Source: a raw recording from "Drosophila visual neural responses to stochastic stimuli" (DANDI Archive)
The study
The authors image neurons of the motion-detection circuit in the optic lobe of living fruit flies by two-photon microscopy while the flies view visual stimuli. They alter ion channel expression in single cell types to ask how the timing of excitatory and inhibitory inputs sets the speed tuning of motion detection.

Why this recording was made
It is one of many, from both manipulated and control flies, collected to measure the response dynamics of individual cell types. Here a female fly carries RNAi against the calcium channel cacophony in the inhibitory amacrine cell CT1. The single panel shows GCaMP6f fluorescence (brighter when calcium rises) in CT1 terminals in the lobula. The clip is an excerpt (raw frames 3621-4400 of 11577), 4 raw frames averaged per movie frame, about 0.31 s apart, 0 to 59.69 s. Times assume 13 Hz; the series header says 3 Hz, taken to be an error. The stimulus shown during the clip is not stored; horizontal stripes or uniform flicker are probably stray stimulus light. Stored frames appear already motion-corrected, so black margins or jumps may occur. Smoothing 1 px; fixed contrast, set for this movie alone; bleaching uncorrected; scale not recorded; orientation may be rotated or mirrored. The clip was not chosen for its content and may be uneventful.

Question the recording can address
Does calcium signal in the CT1 lobula terminals change over this minute, and if so where and when?

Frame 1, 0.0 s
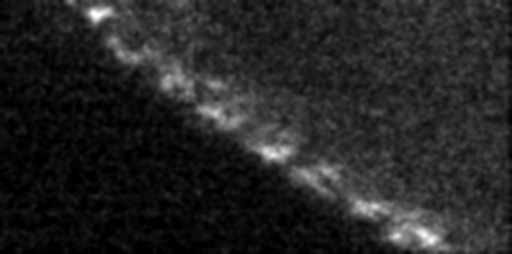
The strip of bright clumps is the terminal layer of CT1, a single GABAergic amacrine cell that, from other work, serves nearly every column of its optic lobe. It arborises in medulla layer M10 and lobula layer Lo1, and its terminals behave as largely separate electrical compartments, so one neuron can act as hundreds of local units. In Lo1, each terminal is driven chiefly by the OFF-pathway neuron Tm9 and inhibits dendrites of the motion detector T5, helping to suppress responses to motion in the non-preferred direction. Cacophony is the pore-forming subunit of the Cav2-type channel that admits calcium at fly presynaptic sites. Knocking it down in CT1 should reduce or reshape terminal calcium signals, and so probes how inhibitory timing sets speed tuning.

At this moment the terminals hold enough GCaMP6f signal to stand out as a thin, broken layer, with clumps that probably correspond to one or a few columnar terminals. The dark side is probably outside the lobula neuropil, and the faint haze opposite probably its deeper layers. Some clumps are brighter than others, but one frame cannot separate higher calcium from more indicator or membrane in focus. Residual baseline fluorescence also cannot show how well the knockdown worked.

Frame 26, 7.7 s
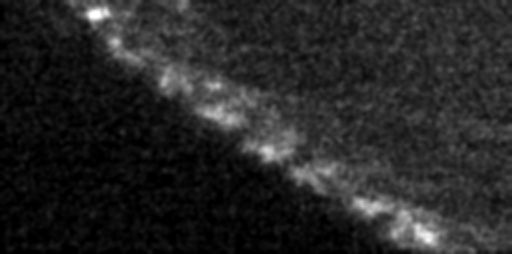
CT1's lobula terminals end these eight seconds near the calcium level they began with, but the layer does not stay flat. Nearly the whole of it dims by about 13% at 1.5 s and 11% at 7.1 s, each for a single frame, and it brightens by about 9% at 6.2 s and again at 7.4 s. The same clumps persist throughout, and no terminal settles at a new level. A mid-layer cluster ends slightly dimmer and more diffuse, within its usual flicker.

CT1's terminals are thought to act separately, so changes shared along the layer need a common cause: a light change across many columns, or the tissue moving along the focal axis. GCaMP6f can rise and decay within a few hundred milliseconds, so single-frame swings alone do not decide between these. A large, sustained response would have been visible and is absent. Either no lasting OFF stimulus reached these columns or cacophony loss blunted calcium entry; the stimulus record and a control fly would be needed to tell.

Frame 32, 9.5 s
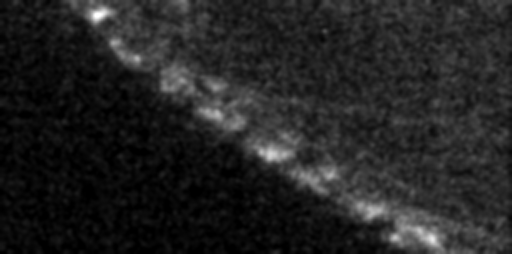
CT1's lobula terminals dim together twice here, by about 13% at 8.0 s and 11% at 9.5 s, around a normal level from 8.3 to 9.2 s. At 8.0 s the upper-end and mid-layer terminals lose about a fifth of their core signal, so the terminals at the two ends do not simply hold steady. The mid-layer cluster is brighter and more compact by 8.3 s, which shows that its softness at 7.7 s was not the start of a steady calcium fall.

A brief light increment across many columns could lower calcium in separate terminals at once, since CT1's lobula terminals reduce their signal to ON bars at the place where OFF bars excite them [PMC8371135]. Movement along the focal axis would also dim the whole layer briefly, and the quick full recovery at 8.3 s suits it at least as well. The frame at 9.5 s is a single dim frame and cannot show whether that fall will last.

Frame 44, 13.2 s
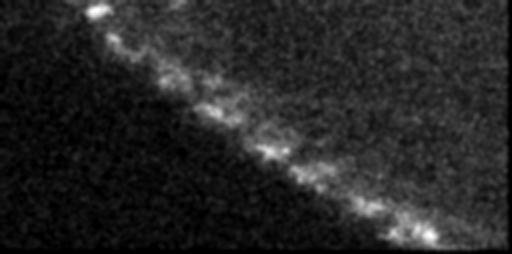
CT1's lobula terminals recover at once from the dim frame at 9.5 s, reaching their usual calcium level by 9.8 s and holding it to within about 6% through 13.2 s. The central clusters change outline from frame to frame, and the small clump on the deeper side of the layer brightens and fades without a trend, so no single terminal moves to a new level. Dark margins appear by about 13 s, so the brain probably moved within the plane and was realigned, yet the layer keeps its brightness; such sideways movement alone does not dim the terminals.

Tm9, the main input here, gives sustained responses to full-field OFF flashes [PMC8371135]. A lasting darkening across these columns might therefore be expected to move many terminals to a new plateau, and none does so. Probably either the drive to these columns is nearly constant, or any fluctuations are too small or fast to survive averaging, perhaps because less cacophony limits calcium entry.

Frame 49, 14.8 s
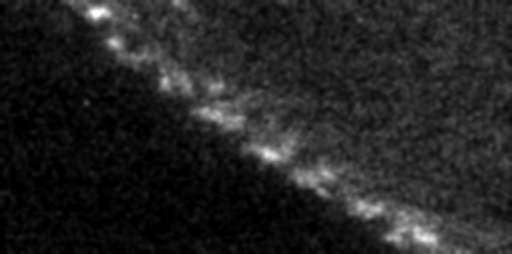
CT1's lobula terminals stay near the same calcium level, with no rise or fall shared along the layer. The mid-layer cluster develops a small, bright core at about 14.5 s, but it is softer again by 14.8 s, and its neighbours do not follow. A brief local calcium rise is possible, but the core sharpens as its outline narrows, and the change is no larger than earlier flicker, so noise or a slight focus shift explains it equally well.

The dark margins recede and the layer shifts slightly over this interval, yet the terminals keep their brightness ranking. This supports the earlier view that the differences between terminals are mostly stable, probably set by how much indicator-filled membrane lies in focus. CT1 is thought to signal with graded potentials, so a steady level could still accompany tonic GABA release onto T5, but calcium fluorescence alone cannot show release.

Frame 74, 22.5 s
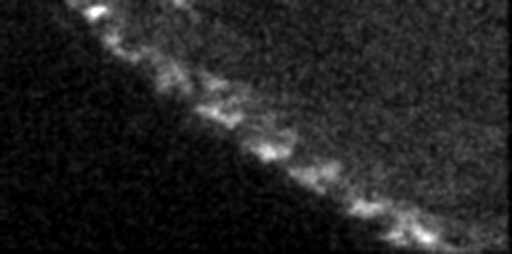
CT1's lobula terminals keep nearly the same calcium level through 22.5 s, and no terminal settles at a new one. The clearest departure is a shared swing. The layer brightens by about 8% at 20.6 s, then falls to about 11% below its usual level by 21.2 s, when the upper-end and mid-layer terminals lose their bright cores. It is back to normal at 21.5 s.

Because CT1's terminals are thought to act separately, a shared swing needs a common cause. A brief brightening across the visual field could do this by reducing Tm9 drive to many columns, letting calcium fall together; CT1's lobula terminals do decrease to ON bars [PMC8371135]. Movement along the focal axis is at least as likely, since the small clump on the deeper side of the layer does not dim while its neighbours do. Dark margins come and go in this interval but not at the dip, so sideways drift does not explain it. The recovery argues against bleaching, and the similar brightness at 14.8 and 22.5 s suggests little indicator was lost.

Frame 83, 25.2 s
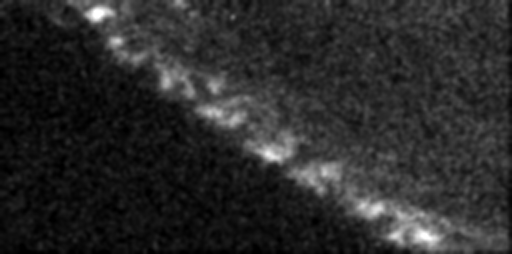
CT1's lobula terminals brighten together by about a tenth between 22.5 and 25.2 s, a slow and shared change unlike the single-frame dips. The layer steps up by about 5% at 23.1 s, wavers, holds near that level from 24.3 s, and stands about 9% above its usual level at 25.2 s. On top of this, single clusters flicker out of step: one near the lower end splits into two compact spots at 23.4 s and looks more diffuse by 24.3 s, and a small spot on the deeper side of another stands out at 24.6 s.

A small, shared calcium rise is possible if many columns receive slightly more OFF drive, and Tm9's sustained responses [PMC8371135] would suit a change over seconds. The terminals keep their outlines and ranking as they brighten, which fits calcium. Slow drift toward better focus could look the same, and the terminals nearest the lower end gain a faint band on their deeper side from about 24.3 s, probably membrane coming into focus. The single-cluster flicker is no larger than noise.

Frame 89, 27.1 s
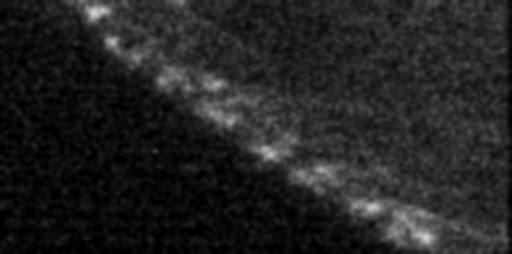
CT1's lobula terminals stay brighter than usual until 26.8 s, then nearly the whole layer dims within one frame at 27.1 s. The shared rise that began near 23 s peaks about 14% above the usual level at 25.5 s and remains 9 to 13% above it from 26.2 to 26.8 s, broken by a one-frame drop at 25.8 s. At 27.1 s the signal is about 17% below usual, a fall of nearly a quarter that includes the bright terminals at both ends.

If the raised level is calcium, many separate terminals gained drive together for a few seconds, and the fall would need that drive to be removed at once, for example by a light increment reducing Tm9 input. GCaMP6f decay, a few hundred milliseconds, could just allow this. However, the layer drops below its usual level, and a small spot on the deeper side of the upper-middle clusters dims less than its neighbours. Movement along the focal axis is therefore at least as likely. One dim frame at 27.1 s cannot show whether this fall will last.

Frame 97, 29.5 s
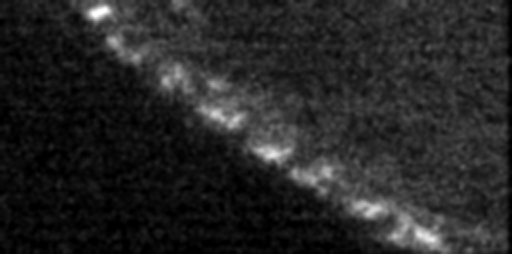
CT1's lobula terminals recover to their usual calcium level by 27.7 s, but not to the raised level they held from 25.5 to 26.8 s, so the dip at 27.1 s also marks the end of that brighter spell. The whole layer then dims a second time, by about 16% at 28.9 s and 10% at 29.2 s, and is back to normal at 29.5 s. The lowest terminal loses most in this second dip, nearly a quarter of its signal.

Two shared dips within two seconds could come from flickering light that repeatedly reduces Tm9 drive to many columns, since GCaMP6f can fall and rise this fast. At 28.9 s, however, the terminals also change outline more than in almost any earlier frame and the layer is displaced slightly, so movement explains at least part of this one. The brightness ranking returns each time, which fits the same membrane moving out of focus and back. The upper-end terminal looks compact at 29.5 s, as do several neighbours, so this is recovery and not a local response.

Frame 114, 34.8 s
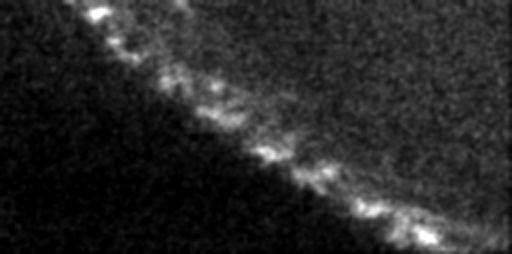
CT1's lobula terminals brighten together over about three seconds, from near their usual calcium level at 31.7 s to about 15% above it at 34.8 s, the strongest shared rise so far. The layer is already 5 to 7% up from 32.6 to 33.8 s and climbs further at the end. Nearly every terminal along the layer takes part, including both ends, by about 11 to 20%. The outlines stay as they were, with the same brightness ranking.

A slow rise common to electrically separate terminals would need more OFF drive to many columns. Tm9's sustained responses [PMC8371135] could supply it, and its slow, proportional course fits calcium better than the one-frame dips do. Cacophony loss need not abolish such a response. Other causes remain: the deeper haze also brightens by up to 14%, so stray light may contribute, and a faint band beside the lowest terminals is clearer at 33.8 and 34.8 s, as if membrane were drifting into focus. This is a possible small calcium response, not an established one.

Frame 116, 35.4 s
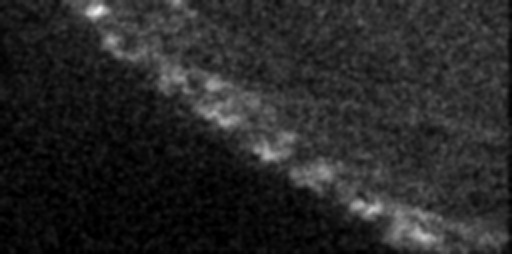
CT1's terminals dim together at 35.4 s, ending the slow brightening that came before. At 35.1 s the layer is still about 13% above its usual calcium level; one frame later it is about 11% below, a fall of roughly a fifth. The lowest terminal and the clusters above it lose most, nearly 30%. The upper-end terminal loses about 20%, and the small spot on the deeper side of the upper-middle clusters very little. The cluster just above the lowest terminal keeps two compact spots.

A real calcium fall would need a drop in drive shared by many columns, such as a light increment reducing Tm9 input. Stray light does rise at this frame: both the deeper haze and the tissue-free side beyond the upper layer brighten while the terminals fade. That light would hide part of the fall, and may even come from the stimulus. But the fall is uneven and the outlines change with a small sideways shift, so movement of the tissue is at least as likely, and this single dim frame cannot show whether the change will last.

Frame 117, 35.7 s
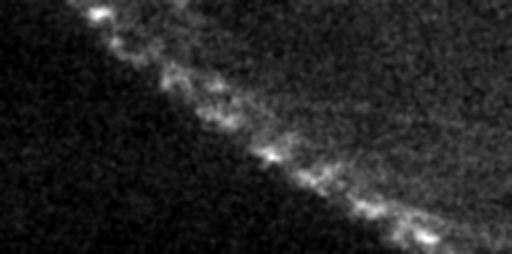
CT1's terminals recover within one frame to about their usual calcium level, so the dimming at 35.4 s was another brief dip. They do not return to the raised level of 34.8 to 35.1 s, so part of the preceding brightening is gone. The lowest and mid-layer terminals regain bright cores, and the cluster below mid-layer sharpens from a diffuse patch into distinct spots. The upper-middle clusters change little, and the terminal just below the upper end dims further, so the rebound is uneven along the layer.

GCaMP6f can rise this fast, and a return of Tm9 drive could restore calcium in many columns. The haze deeper in the lobula darkens at the same time, but the tissue-free side darkens too, so this probably reflects less stray light rather than membrane leaving the focal plane. The uneven rebound and altered outlines still suggest that tissue movement contributes. Nothing here shows a sustained change in CT1's inhibitory state.

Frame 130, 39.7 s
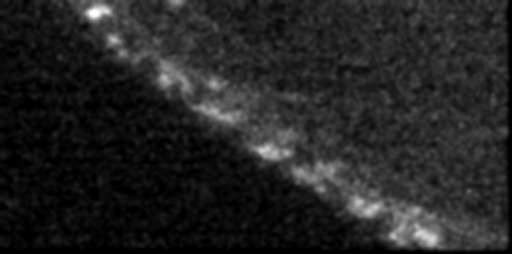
CT1's lobula terminals stand slightly above their usual calcium level at 36.0 s, about 5%, and sink gradually to about 5% below it by 39.7 s. The dip at 35.4 s therefore leaves no lasting loss, and the change over these four seconds is a slow, small decline. The mid-layer terminal keeps its bright core through 39.1 s, and its deeper branch is clear at 36.0 to 36.3 s without the core dimming, so core and branch do not simply trade brightness.

By 39.7 s the mid-layer core, its upper neighbour and the lowest terminal are each more than a tenth dimmer, while the upper-end terminal stays bright. The decline could be calcium relaxing after the raised level near 35 s, as slow withdrawal of OFF drive would produce. Slow drift out of focus would look similar. Dark margins are present from about 38.2 s, so the brain was displaced within the plane, but the brightness does not change when they appear. Nothing here tells how far cacophony loss limits calcium entry.

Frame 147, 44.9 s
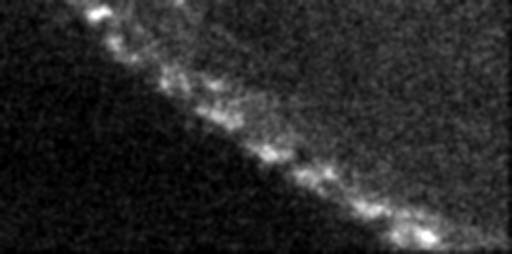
CT1's lobula terminals return to their usual calcium level by 40.0 s and hold it to within about 3% until 44.6 s, so the softening at 39.7 s was not the start of a local fall. At 44.9 s nearly the whole layer brightens by about 10% in one frame, a shared rise that a single frame cannot show to be lasting. The lowest terminal has its single bright core again by 40.6 s, and the mid-layer core is compact by about 41.5 s.

The terminal just above mid-layer changes shape several times, appearing thin at 44.0 s and wider by 44.9 s. The small spot on its deeper side fades around 41.5 and 43.1 s and returns each time, out of step with the mid-layer core. Brief, independent calcium changes in separate terminals could do this, but so could noise and small focus shifts. The brightening at 44.9 s needs a common cause, either more OFF drive to many columns or better focus, and the unchanged outlines do not decide between them.

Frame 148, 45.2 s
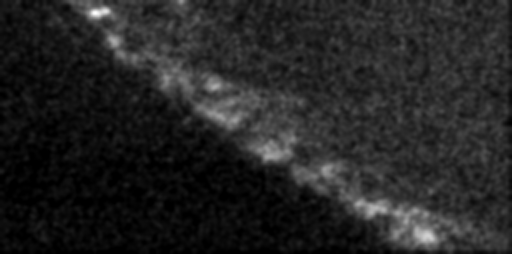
CT1's lobula terminals dim together again within one frame, falling by about a fifth from the bright frame at 44.9 s to about 12% below their usual level. The cluster below mid-layer and the lowest terminal fade most, by more than a quarter. The mid-layer terminal loses its compact core, and the upper-end terminal becomes thinner and loses about a fifth of its signal, so both ends take part.

If calcium is falling, terminals thought to act separately would need a shared cause, such as a light increment briefly reducing Tm9 drive to many columns, and GCaMP6f can decay this fast. The layer does not move sideways or blur in this frame, which rules out simple smearing by in-plane motion. But faint membrane on the deeper side fades less than the cores, notably beside the mid-layer terminal and the upper-middle clusters. A small shift along the focal axis would produce that, and probably explains at least part of the dip. This single dim frame cannot show whether it will last.

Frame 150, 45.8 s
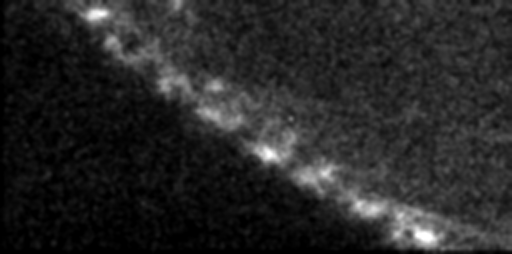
CT1's lobula terminals recover most of their signal by 45.5 s and overshoot it at 45.8 s, when the layer is about 8% above its usual calcium level. The dimming at 45.2 s was therefore another brief dip and not a lasting fall. The mid-layer terminal has its compact core back at 45.5 s and is sharper still at 45.8 s, and its deeper branch brightens with it. The lowest terminal's core returns over the same frames, and the cluster below mid-layer, which faded most, refills and shows a distinct spot on its deeper side. The upper-middle clusters brighten least, so the rebound is uneven.

Restored Tm9 drive could raise calcium this quickly in many columns, and core and branch brightening together is compatible with that. Yet the deeper branch of the mid-layer terminal tightens into a loop at 45.5 s, and calcium entry alone should not redraw outlines, so movement through the focal plane probably contributes. A brightening on either side of the dip, at 44.9 and 45.8 s, is no longer than a frame or two and shows no sustained change in activity.

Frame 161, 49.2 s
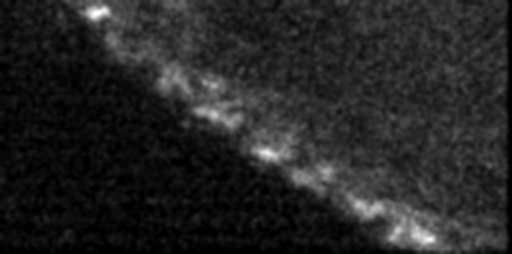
CT1's lobula terminals settle from the bright frame at 45.8 s and hold their usual calcium level to within about 2% until 48.9 s, then slip about 5% lower at 49.2 s. The clearest local change is in the terminal just below the upper end, which weakens from about 47.7 s and has lost roughly a third of its peak signal at 49.2 s while the upper-end terminal beside it stays bright. The cluster below mid-layer also varies, with two spots at 47.1 s, a brighter patch at 48.6 s and a dimmer one at 49.2 s, but it keeps no level for long.

A fall confined to one terminal is what an electrically separate compartment could produce if its own Tm9 input weakened. Its outline breaks up as it fades, however, so membrane slipping out of the focal plane at that end of the layer is at least as likely. At 49.2 s the lowest terminal's core is also broken up, which suggests that tissue position is changing in more than one place.

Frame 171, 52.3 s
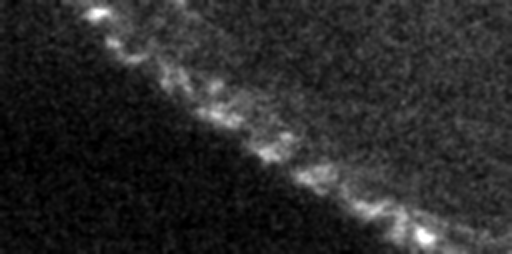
CT1's lobula terminals dim together by about 18% at 49.5 s, the deepest shared dip up to this point, and recover fully by 49.8 s. Every terminal takes part, from the upper end to the lowest, and the layer neither blurs nor shifts much in that frame. From 49.8 s the overall level stays near normal, ending about 5% up at 52.3 s. The terminal just below the upper end stays about a tenth dimmer than usual until 51.4 s and then regains its spots by 52.3 s, the one local change here that lasts a few seconds.

A fall this brief and shared needs a light change across many columns or movement along the focal axis; sideways smearing is excluded by the unchanged sharpness. The local fade and return could be a weaker Tm9 input to one compartment, but neighbouring outlines change with it. By 52.3 s the lowest terminal has a single bright core and the mid-layer core is softer while its deeper branch tightens into a spot, opposite changes that suit a slight tilt or focus shift. Nothing shows a sustained change in drive along the layer.

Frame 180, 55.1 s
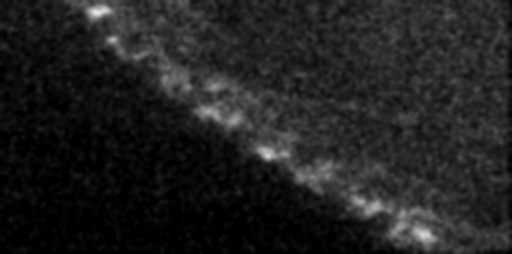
CT1's lobula terminals ease back from about 5% above to 3% below their usual calcium level by 54.8 s, then dim together within one frame at 55.1 s to about 20% below it, the deepest dip so far. The cluster below mid-layer fades most, its lower neighbour and the lowest terminal lose about a fifth of their core signal, and the upper-end terminal about 15%. The mid-layer terminal keeps most of its compact core while the membrane around it and its deeper branch fade.

The marked dips come at 27.1, 28.9, 35.4, 45.2, 49.5 and 55.1 s, with gaps from about 2 to 10 s, so they follow no regular rhythm. A randomly varying stimulus that lowers Tm9 drive across many columns could produce this, and so could occasional movements of the fly. The layer neither shifts nor blurs at 55.1 s, which excludes in-plane motion. What remains is a shared calcium fall or a brief shift along the focal axis; the survival of one core while its branch disappears favours the second. A single dim frame cannot show whether this fall will last.

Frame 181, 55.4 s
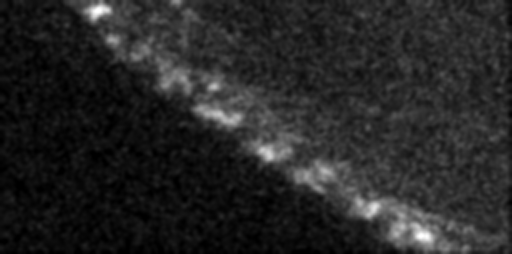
CT1's lobula terminals recover within one frame, back to within about 2% of their usual calcium level, so the dimming at 55.1 s was another brief dip and not a lasting fall. The cluster below mid-layer brightens most and regains a distinct spot on its deeper side, its lower neighbour's core strengthens, and both end terminals are bright again. The mid-layer core, which had kept most of its signal, gains little in peak but spreads as the membrane around it returns.

Restored OFF drive could raise the GCaMP6f signal this fast in many columns. But Tm9's responses to OFF are sustained in other work [PMC8371135], so a fall and full return within about 0.6 s would need a very brief light change. The haze deeper in the lobula stays the same through the dip and recovery, which shows that laser power and the detector did not falter and that the change belongs to the terminal layer. The terminal above mid-layer joins from two spots into one thin band, so brief movement through the focal plane is still the likelier cause, though a calcium contribution cannot be excluded.

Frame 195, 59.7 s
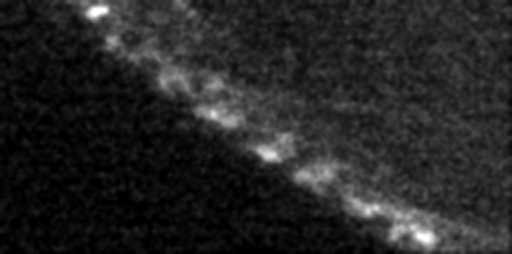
CT1's lobula terminals end the clip at their usual calcium level, within about 4% from 55.4 s to 59.7 s and with no further shared dip. The mid-layer core varies most, dim at 56.6 and 57.2 s and compact again by 59.7 s, while its deeper branch is a distinct patch at the end. The lowest terminal opens into an arch with two spots at 58.2 s, then regains its dominant core, and the upper-end terminal stays bright. Local calcium flicker is possible, but these reversible changes of outline fit small focus shifts or noise better.

Over the minute, the terminals show two kinds of shared change: irregular one- or two-frame dips that always recover, and two slower brightenings of 14 to 15%, peaking at 25.5 and 34.8 s, that also fade. The slow rises are the better candidates for calcium, because the outlines stay the same. No terminal ends at a clearly new level, apart from a slight fading of the one just below the upper end. Steady drive, averaging of fast responses or reduced calcium entry could each explain the small size of these changes; separating them needs the stimulus record and matched controls.

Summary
CT1 is a GABAergic amacrine cell whose Lo1 terminals, in other work, act as nearly separate units. Driven mainly by the OFF-pathway neuron Tm9, they inhibit T5 dendrites and help set direction and speed tuning. Voltage-gated channels such as cacophony should help turn that drive into terminal calcium. In this knockdown fly, the same terminals remain visible from 0 to 59.7 s, with largely the same brightness ranking and no net loss of signal. Two kinds of change are shared along the layer. Brief dips of about 10 to 20% last one or two frames and always recover; the deepest are at 27.1, 28.9, 49.5 and 55.1 s, with others at 1.5, 7.1, 8.0, 9.5, 21.2, 35.4 and 45.2 s. Slower brightenings build over a few seconds to about 14% at 25.5 s and 15% at 34.8 s, then fade. The dips are neither blurred nor, mostly, displaced, so they are not sideways motion; brief movement along the focal axis or a shared calcium fall could cause them. The slow rises keep the terminals' outlines and are the better candidates for calcium, but focus drift and stray light are not excluded.

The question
The movie answers this partly. Terminal signal does change, along the whole layer rather than in one place: it climbs between 22.5 and 25.5 s and between 31.7 and 34.8 s, and it drops briefly at the times above. At 34.8 s nearly every terminal is 11 to 20% brighter than usual; at 55.1 s the layer is about 20% dimmer, and it has recovered by 55.4 s. The one local change lasting seconds is a fading of the terminal just below the upper end from about 47.7 to 51.4 s, with altered outlines. Whether any of these is calcium is not settled. The quiet cannot be attributed to cacophony loss: a clip from a control fly is just as quiet, with slow changes below 10%, whereas clips from two other cacophony-RNAi flies show layer-wide rises lasting seconds, of about 30% in one and nearly twofold in the other. Stimuli are unknown in all of them.

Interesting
First, the dips are irregular, with gaps from under 1 s to nearly 12 s, and shared by terminals that are thought to be electrically isolated. Random wide-field light changes or small movements of the fly could cause this. The haze deeper in the lobula hardly changes in most of them, so a laser or detector fault is unlikely. Confidence that they are real is high, but low as to cause. Stimulus timestamps, behavioural video and a calcium-insensitive red marker in CT1 would separate these.

Second, each slow brightening ends in an abrupt dip, at 27.1 and 35.4 s, after which the signal returns to normal and not to the raised level. This could be OFF drive building up and then being cut off by a light increment, or tissue drifting slowly and then being jolted back. With two events, confidence is low. The same stimulus repeated in this fly and in controls, with the red marker, would test it.

Third, terminals differ in brightness, yet their ranking largely persists. This most likely reflects indicator content or membrane in focus, but unequal resting calcium or uneven knockdown is possible. I am confident of the persistence, not of its cause. A ratiometric or lifetime calcium sensor and cacophony staining in the same terminals would test it.

